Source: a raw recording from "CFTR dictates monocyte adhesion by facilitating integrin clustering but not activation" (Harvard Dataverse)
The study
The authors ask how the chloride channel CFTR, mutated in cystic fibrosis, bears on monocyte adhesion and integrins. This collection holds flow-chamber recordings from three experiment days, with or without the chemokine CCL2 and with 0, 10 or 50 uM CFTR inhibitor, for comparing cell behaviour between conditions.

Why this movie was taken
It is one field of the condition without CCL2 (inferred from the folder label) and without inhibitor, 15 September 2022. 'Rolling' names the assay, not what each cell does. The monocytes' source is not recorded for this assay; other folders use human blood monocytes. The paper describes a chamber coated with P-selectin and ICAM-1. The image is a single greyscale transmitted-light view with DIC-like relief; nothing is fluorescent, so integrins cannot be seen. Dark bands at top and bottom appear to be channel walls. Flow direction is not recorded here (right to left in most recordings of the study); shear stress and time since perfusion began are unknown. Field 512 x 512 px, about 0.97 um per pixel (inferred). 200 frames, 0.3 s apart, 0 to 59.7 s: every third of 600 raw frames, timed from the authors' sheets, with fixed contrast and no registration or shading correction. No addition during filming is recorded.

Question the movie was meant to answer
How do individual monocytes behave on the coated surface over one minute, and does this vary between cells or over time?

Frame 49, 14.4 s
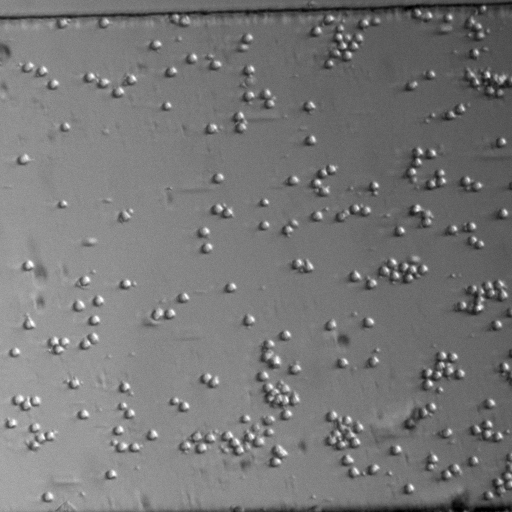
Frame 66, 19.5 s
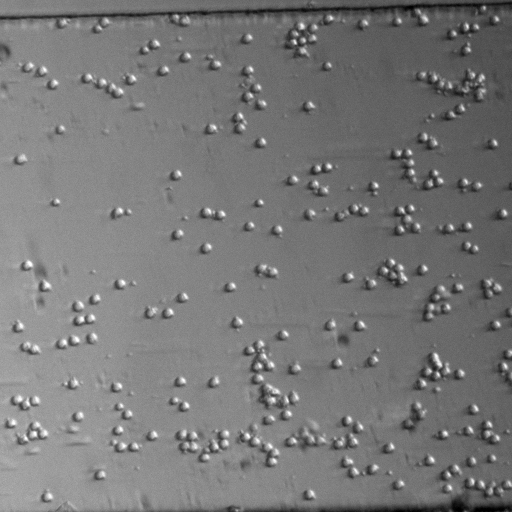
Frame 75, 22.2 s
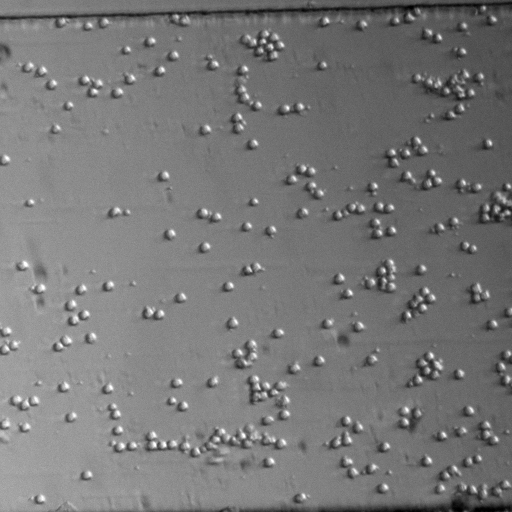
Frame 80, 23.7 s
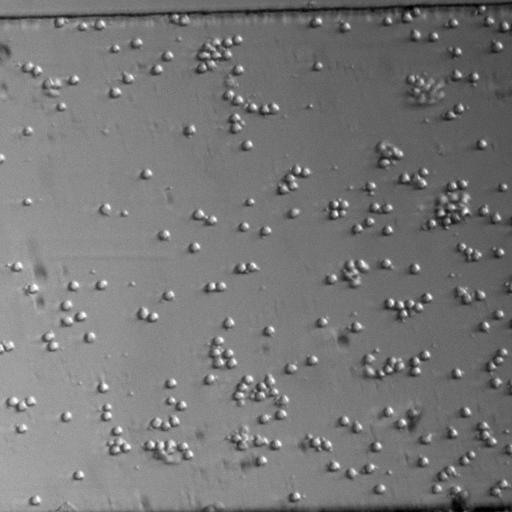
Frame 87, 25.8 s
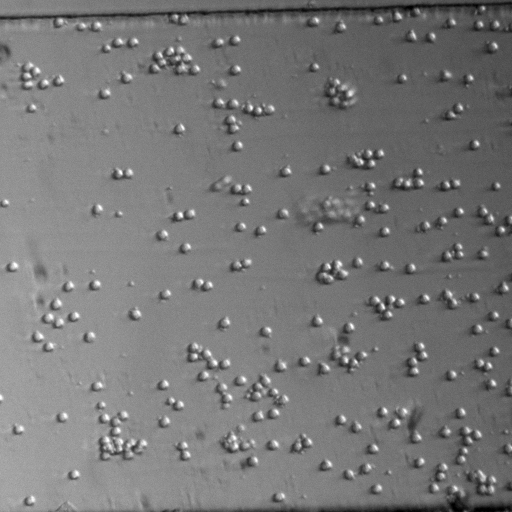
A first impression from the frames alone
An unrecorded flow increase splits the recording into two mechanical regimes. Frames: streaks of free cells lengthen from about 30 to over 100 um. Over the same seconds, bound cells far apart all speed up, with the median rising from 0.3 um/s or less to about 3.5 um/s. Knowledge: more force per bond speeds selectin rolling. Inference: pumped flow rose, perhaps because filming began during start-up, since a second field of the same condition rolls at the later speed throughout. This is an unplanned force-step test of the same cells, and pooling the two parts could imitate or hide a treatment effect of CFTR inhibitor or CCL2.

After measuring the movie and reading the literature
Flow rose mid-recording and set slow monocytes rolling
About 15 to 23 seconds into this one-minute film the fluid sped up, and 73 of the 81 monocytes that could be followed through the change moved faster afterwards, so the two parts of the film are not one experimental condition.

What cannot be shown comes first. The speed of free cells after about 22 s could not be measured by two methods, the pump log is absent, and the source paper could not be opened. The flow rise itself is well supported; its final size and its reason are not.

Monocytes in this field pass through two regimes. Up to 18 s about half are nearly still and the median is about 0.3 um/s; after 24 s about 5% are still and the median is 2.2-2.6 um/s. Of 81 cells followed through the change, 73 sped up, 8 did not, and 20 of 26 nearly motionless cells began to move. In field 2, with the same windows, 45 of 84 sped up, and none of the five other movies shows the step. The paired sample is incomplete: 103 of 184 cells were not followed to the end of the window, through detachment, exit or lost tracking.

Freely drifting cells serve as flow markers. They move about 66 px between frames at first, then 84, 110-121 and 152 px by 21 s. Their smear within an exposure lengthens too, although it lagged at 16.5-19.5 s. Late in the movie, steps of 40-120 px vanish: 0 pairs from 137 streaks against 70 from 191 early on. Brightness, pixel noise, walls and debris are steady.

Could the excerpt have produced this? The movie is every third raw frame, with no averaging, projection or registration. Even subsampling cannot create a mid-movie change, nor lengthen smear within an exposure. An uneven raw frame interval cannot be checked without timestamps, but would not lengthen streaks.

The first reader was right in substance. The sustained median is about 2.4, not 3.5 um/s; the change is a ramp over 15-23 s; streaks over 100 px are the longest tenth. Flow was nearly steady for 10-15 s beforehand, so start-up during filming is only one possibility beside a new setting or a cleared blockage.

The biology is expected: on P-selectin with or without ICAM-1, neutrophils and HL60 cells roll faster as shear rises above a low threshold (PMC10164934). What is left as new is one accidental same-cell step in monocytes, at unknown shear. That greater drag caused the faster rolling is inferred from timing; bonds and integrins were not seen.

The practical value is quality control for this file. Its first 18 s differ strongly from its own later part and from field 2. Whether those seconds entered the published comparison is unknown, so any bias there remains untested.

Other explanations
1. Exposure or frame interval changed: about 0.02. Exposure alone would not raise displacement, interval alone would not lengthen streaks; brightness and noise are constant. Streak width lagging displacement at 16.5-19.5 s is the one point that fits an interval change, but streaks then lengthened too.
2. Free cells travelled higher above the floor: about 0.03. It could explain faster, longer, fainter streaks, but not 73 of 81 surface cells speeding up in all regions. Height was not measured.
3. Adhesion loosened at constant flow: about 0.01 as sole cause, since free cells also accelerated. As a contributor it is untested.
4. Collisions or crowding released cells: about 0.02 as main cause. Interior track endings go from 10-19 per 3 s (3-18 s) to 25 and then 46 at 21-24 s, and stay at 24-47 afterwards; endings mix detachment with lost tracking. Clusters visibly break up, so a local contribution is likely.
5. Stage drift or tracking error: excluded as main cause. Walls and debris moved at most 0.8 px, and the same tracker finds no step in 5 movies.

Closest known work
Nearest opened: PMC10164934 (passages): neutrophils and HL60 cells on P-selectin with or without ICAM-1 roll slower and then faster as wall shear rises, with a threshold at 0.2-0.3 dyn/cm2. Same: ligands, and faster rolling at higher shear. Differs: cell type and separately set stresses; the passages read describe no step on the same cells. Left as new: only one accidental same-cell step in monocytes at unknown shear.
PMC13685610 (opened, passages): same group, integrin clustering; no flow step found.
PMC7013535 (not opened, abstract): catch-bond model in which cell state depends on shear rate; theory only.
PMC4928115 (not opened, abstract): neutrophils rolling on P-selectin at 10 dyn/cm2; tethers and slings, no low-to-high step in the abstract.
PMC7281095 (not opened, abstract): air compliance steadies syringe-pump flow with a delay; bears on how flow could lag, not on adhesion.

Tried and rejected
Late free-cell speed by cross-correlation and by same-row pairing: no usable signal in this movie after 22 s, nor in field 2. Streak counts alone: biased, since longer streaks fade below detection. Streak widths in the four other, crowded movies: masking leaves 12-28% of pixels, so their flow was not compared with this one. A first pixel-noise measure was quantised and useless; replaced by difference rms. Five faint static tracks, one drifting 5.9 px and one 1.1 px, were a poor drift test; replaced by registration of walls and debris. Small growth of bound-cell mean before 15 s (0.55 to 0.9 um/s) is not separable from the slight flow rise and newly landed cells.

